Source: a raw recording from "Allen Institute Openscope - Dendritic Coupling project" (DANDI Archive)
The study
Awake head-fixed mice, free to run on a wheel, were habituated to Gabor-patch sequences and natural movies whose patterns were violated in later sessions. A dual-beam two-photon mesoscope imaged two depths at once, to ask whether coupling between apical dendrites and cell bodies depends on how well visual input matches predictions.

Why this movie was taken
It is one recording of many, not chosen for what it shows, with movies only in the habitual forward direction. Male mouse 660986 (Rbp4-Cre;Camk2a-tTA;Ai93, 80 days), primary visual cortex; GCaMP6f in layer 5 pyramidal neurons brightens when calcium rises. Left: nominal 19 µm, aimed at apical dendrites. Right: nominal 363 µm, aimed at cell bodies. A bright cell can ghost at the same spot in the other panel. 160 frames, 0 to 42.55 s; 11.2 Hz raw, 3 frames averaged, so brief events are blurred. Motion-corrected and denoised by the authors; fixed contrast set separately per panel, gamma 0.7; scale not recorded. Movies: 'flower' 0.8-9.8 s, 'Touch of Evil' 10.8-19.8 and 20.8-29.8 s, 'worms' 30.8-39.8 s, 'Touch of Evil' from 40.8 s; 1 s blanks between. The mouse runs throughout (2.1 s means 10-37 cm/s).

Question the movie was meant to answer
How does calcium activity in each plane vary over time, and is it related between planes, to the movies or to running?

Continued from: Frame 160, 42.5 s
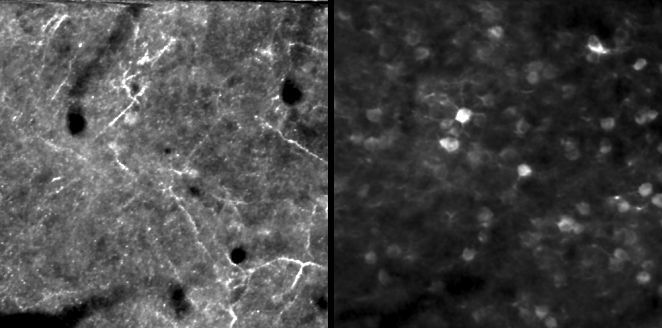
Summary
Layer 5 pyramidal neurons integrate input in somata and superficial apical tufts. Spikes travelling back from the soma, or spikes generated in the dendrite, can raise calcium in the tuft. Here sparse somatic transients, probably spike bursts, alternated with staggered recruitment of many tuft branches and several somata. Broad waves came near 2.1 s, 3.2-4.5 s, 9.6 s, 12.8-13.4 s, 15.8 s, 17.7 s, 21.7-22.5 s, 24.4-25.4 s, 32.4-33.0 s, 35.3 s, 37.0 s and 42.3-42.5 s. Several tufts lit again in nearly the same branch pattern, sometimes in different movies. Tufts usually dimmed first (median half-decay about 0.37 s, somata 0.53 s). Neighbouring cells often took turns. The last wave was still growing at the end, with more tuft area lit than at any earlier moment, while only a few somata were vivid. Shared feedback or arousal could recruit such scattered cells, but that is a guess.

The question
Partly answered. Activity varies strongly in both planes and is related between them: leaving ghost positions out of the tuft measure, the lit areas correlate over time (r = 0.60, above every time-shifted comparison). This is a population association; no trunk links a tuft to its soma. Both planes were quietest from about 0.5 s into each blank to 0.5 s after the next onset. The same dip appeared in both other recordings of this mouse and one of two from stationary mice, so the movies probably sustain activity. Locking to single scenes is not supported: predicted repeats at 22.6-23.1, 27.7 and 28.5-29.0 s failed, and a tuft lit 6.9 s into the first 'Touch of Evil' lit 1.1 s into the second. Running speed in 2.1 s means did not track activity (rank correlation near 0), but the mouse never stopped, so faster or stationary effects are untested. Forward movies alone cannot test prediction.

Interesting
1. Tufts darken before somata. Faster dendritic clearance is likely, and single layer 5 cells show slower somatic kinetics elsewhere [PMC6974354]; continued firing adds to it, since one soma held a plateau from 22.2 to 24.6 s. Test with single-cell labelling, faster imaging and somatic recording.

2. The cell above the triangular neuron flared 1.1-2.0 s into all three 'Touch of Evil' showings, with the same tuft around a small vessel (13.1, 22.2-22.5, 42.5 s). It may prefer this opening, and the tuft may be its own. Confidence is low: it also fired in a blank and, at 15.5 s, without that tuft. Test with many repeats and by tracing the trunk.

3. Many tufts light with few vivid somata (9.6, 42.5 s). Parents outside the plane are likeliest, since elsewhere only about 1.4% of tuft events lacked a somatic one [PMC6974354]. Feedback-driven dendritic spikes remain possible. Abnormal synchrony is unlikely: it was absent in 11 mice of this genotype, though present in all 4 with germline recombination [PMC5604087]. Test by silencing feedback, tracing parents and recording field potentials.

